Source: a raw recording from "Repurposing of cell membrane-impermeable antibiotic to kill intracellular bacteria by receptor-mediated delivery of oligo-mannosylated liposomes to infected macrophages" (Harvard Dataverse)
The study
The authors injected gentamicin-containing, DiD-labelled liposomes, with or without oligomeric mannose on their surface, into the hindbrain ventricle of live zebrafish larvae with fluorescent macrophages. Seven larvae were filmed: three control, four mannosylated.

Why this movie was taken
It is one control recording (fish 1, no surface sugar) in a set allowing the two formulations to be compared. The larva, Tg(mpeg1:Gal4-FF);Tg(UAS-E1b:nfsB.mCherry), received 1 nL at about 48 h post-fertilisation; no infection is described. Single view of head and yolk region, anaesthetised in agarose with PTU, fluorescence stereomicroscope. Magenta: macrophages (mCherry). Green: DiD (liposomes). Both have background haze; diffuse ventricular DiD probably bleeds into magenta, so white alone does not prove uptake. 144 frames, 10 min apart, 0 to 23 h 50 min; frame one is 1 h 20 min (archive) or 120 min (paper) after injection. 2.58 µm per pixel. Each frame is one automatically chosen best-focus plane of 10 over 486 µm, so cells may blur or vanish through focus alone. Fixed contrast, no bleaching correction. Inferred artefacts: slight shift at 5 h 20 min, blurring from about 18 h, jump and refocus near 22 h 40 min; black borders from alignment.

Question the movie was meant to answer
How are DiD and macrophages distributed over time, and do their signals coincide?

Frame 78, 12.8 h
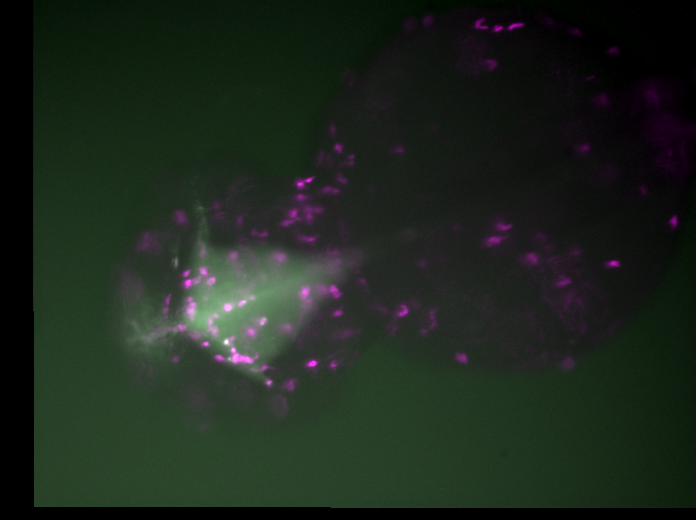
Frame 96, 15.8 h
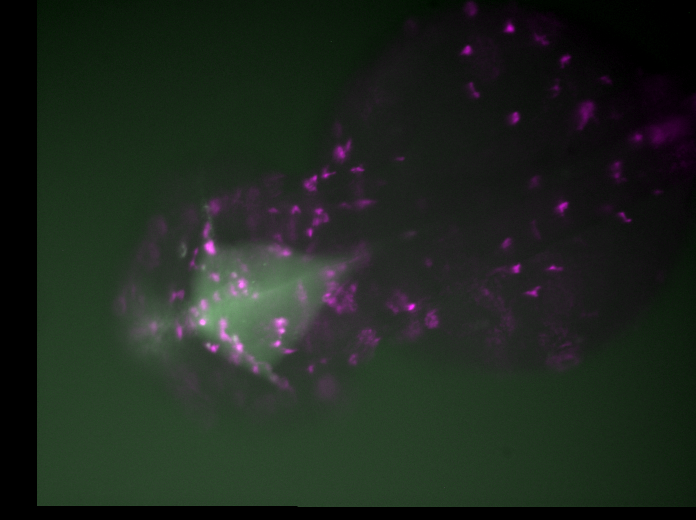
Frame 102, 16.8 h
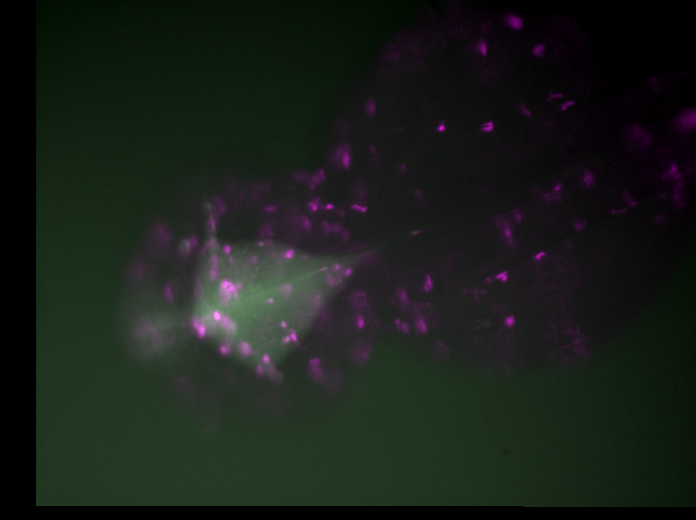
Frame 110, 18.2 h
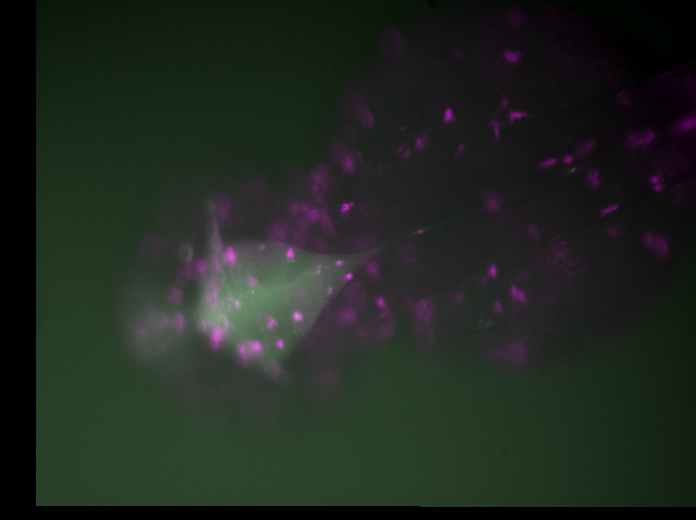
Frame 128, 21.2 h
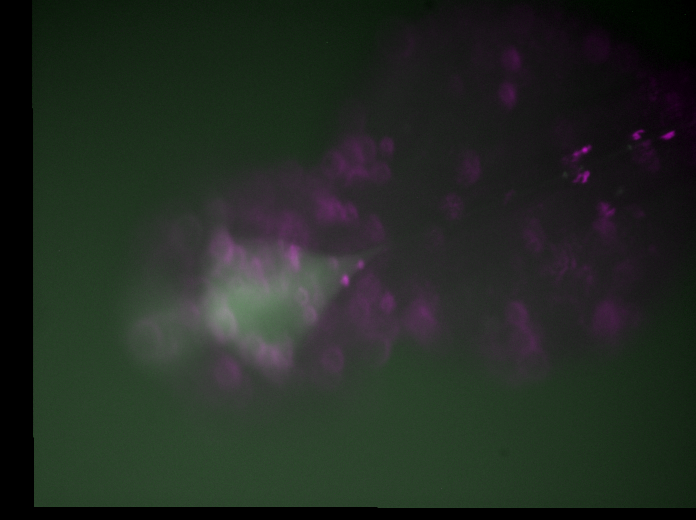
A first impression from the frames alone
A DiD-rich body leaves the ventricle margin, crawls about 140 µm, then lodges outside it for about nine hours. Frames: a compact DiD-bright body separates from the front margin near 10.8 h, travels outside it until about 14.5 h, then stays nearly in place. After refocusing (22.8 to 23.8 h) a cell-sized spot in the same place carries both signals. At first its mCherry is hard to separate from bleed-through; from about 12.5 h it is distinct. Inference: a phagocyte carried liposome lipid out of the ventricle into tissue or overlying skin and then became sessile. The late mCherry could mean a weakly expressing macrophage, a mosaic Gal4/UAS cell, or another phagocyte (such as a neutrophil) later contacted or engulfed by a macrophage. Export of cargo followed by arrest is a different fate from that of the regrouping cells over the pool. Identity is not continuous through the defocused gap.

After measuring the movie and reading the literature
Liposome-dye-carrying body moves forward and parks
In one zebrafish larva, one small cell-like body carrying injected liposome dye moved about 140 µm from the edge of the hindbrain pool and stopped close to a faint dye-marked line that was already there; whether it left the brain's fluid spaces cannot be told.

What could not be tested comes first: depth, cell type, and whether any brain or ventricle wall was crossed. Each displayed frame is one chosen plane, and the raw stacks were not available. The result rests on one body in one larva.

That body is real. A cluster of dye granules separates from the front edge of the hindbrain pool between frames 66 and 71. Against the fixed granular recess it moves 136 µm by frame 84, in uneven steps with a slow stretch at frames 76-83. Frame drift is removed by this measure, and focus selection cannot create such a sideways path. Projection could still make a body above or below the pool look as if it left it.

It then stays within 34 by 18 µm over frames 84-103, which is 3.2 hours. Its out-of-focus ring remains by eye to frame 120 and faintly at 128. A spot at a similar place appears at frames 138-144 after 1.5 hours without a trace. The nine-hour stop is therefore likely, not proven.

A weakly expressing macrophage is the best guess. Red relative to dye is mostly above the dye-only recess (0.82-1.32 at frames 76-96 against 0.59-0.71 in most reference frames), and was so by frames 70-72, so later engulfment by a macrophage is not needed. But one dim reference frame gave 1.07, the reference was not measured at the body's own frames, some body frames fall low, and red follows dye almost pixel for pixel. A neutrophil or dying cell remains possible. The colour is ordinary for dye spots in this fish (median 1.28).

The first reader's 'into tissue or skin' is not supported. A faint dye streak ran outside the pool margin from frame 1, and the body stopped close to it. Other larvae show comparable dye lines ahead of the pool, so I infer a forward ventricle arm or boundary fold. The body did not travel along the streak: it was about 30 µm to one side midway and met it only at the end, so the stop there may be chance.

Dye spots ahead of the pool are visible late in five of five other larvae opened, but no exit or stop was tracked in any, and automatic counts showed no consistent rise. They show that such spots are common, not that this behaviour repeats.

The source paper was unreadable; its record does not mention this. The nearest opened paper reports loaded phagocytes migrating to wounds in larvae. What is left as new is one path and one stop: a modest case of known cell behaviour.

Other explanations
(a) Another phagocyte such as a neutrophil, its red from bleed-through or contact: 20%. For: dim dye-locked red; bright macrophages touch it at frames 98-103. Against: red mostly above reference; at least 3.2 h parked. Neither is decisive. (b) Dying cell or debris, carried then dropped: 13%. For: compact, dim red, stops. Against: shape changes at 138-144 by eye, though focus can mimic this. (c) Liposome clump moved by fluid or dragged by macrophages: 10%. For: macrophages adjoin it at 68-76. Against: red/green mostly above recess deposit; slow uneven steps. (d) The track to frame 84 is not one body: 2%; body and old faint patch are both visible at 76-82 and merge at 83-84. Separately, about 15% that the 138-144 spot is a different object. Passive frame drift is excluded by the landmark-relative track. Projection: a body above or below the pool could appear to leave its edge without crossing a wall; this is not excluded. Best-focus selection can alter size, brightness and shape but cannot make the 140 µm sideways path. Display saturation is unlikely for DiD: at most about 11 saturated green pixels per whole frame in eight frames checked.

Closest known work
Nearest opened: PMC11385641 (passages). Same: synthetic particles are engulfed by macrophages and neutrophils in live zebrafish larvae, and already loaded phagocytes migrate (to a wound). Differs: particles from circulation, not the hindbrain pool; no parking in the passages read. Left as new: only this one path from the pool edge and stop near an older dye line. PMC4915066 (opened, one passage; abstract): fluid exchange between larval brain ventricles; makes dye in forward arms plausible; no cells. PMC9386030 (not opened; abstract): macrophages colonising larval midbrain as microglia, no cargo. PMC10826345 and PMC7658321 (not opened; search results): cryptococcal cells inside macrophages, and macrophage migration in mycobacterial infection; not compared in detail.

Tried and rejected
Aperture red/green ratio before frame 76: contaminated by neighbours. DiD flux as a test of uptake of the old streak: about 5,000 at frames 88-90 against mostly 1,900-3,000 before and 2,000-3,750 after; focus cannot be separated from uptake. Tracing before frame 66: a bright DiD cluster at the pool corner in frames 56-64 is a possible origin, not one traceable object. Counting out-of-pool spots in other fish: mask failures and deposits, no consistent rise. Not run: ring position in frames 106-128, bleed-through reference after frame 50, cell tracks in other fish.

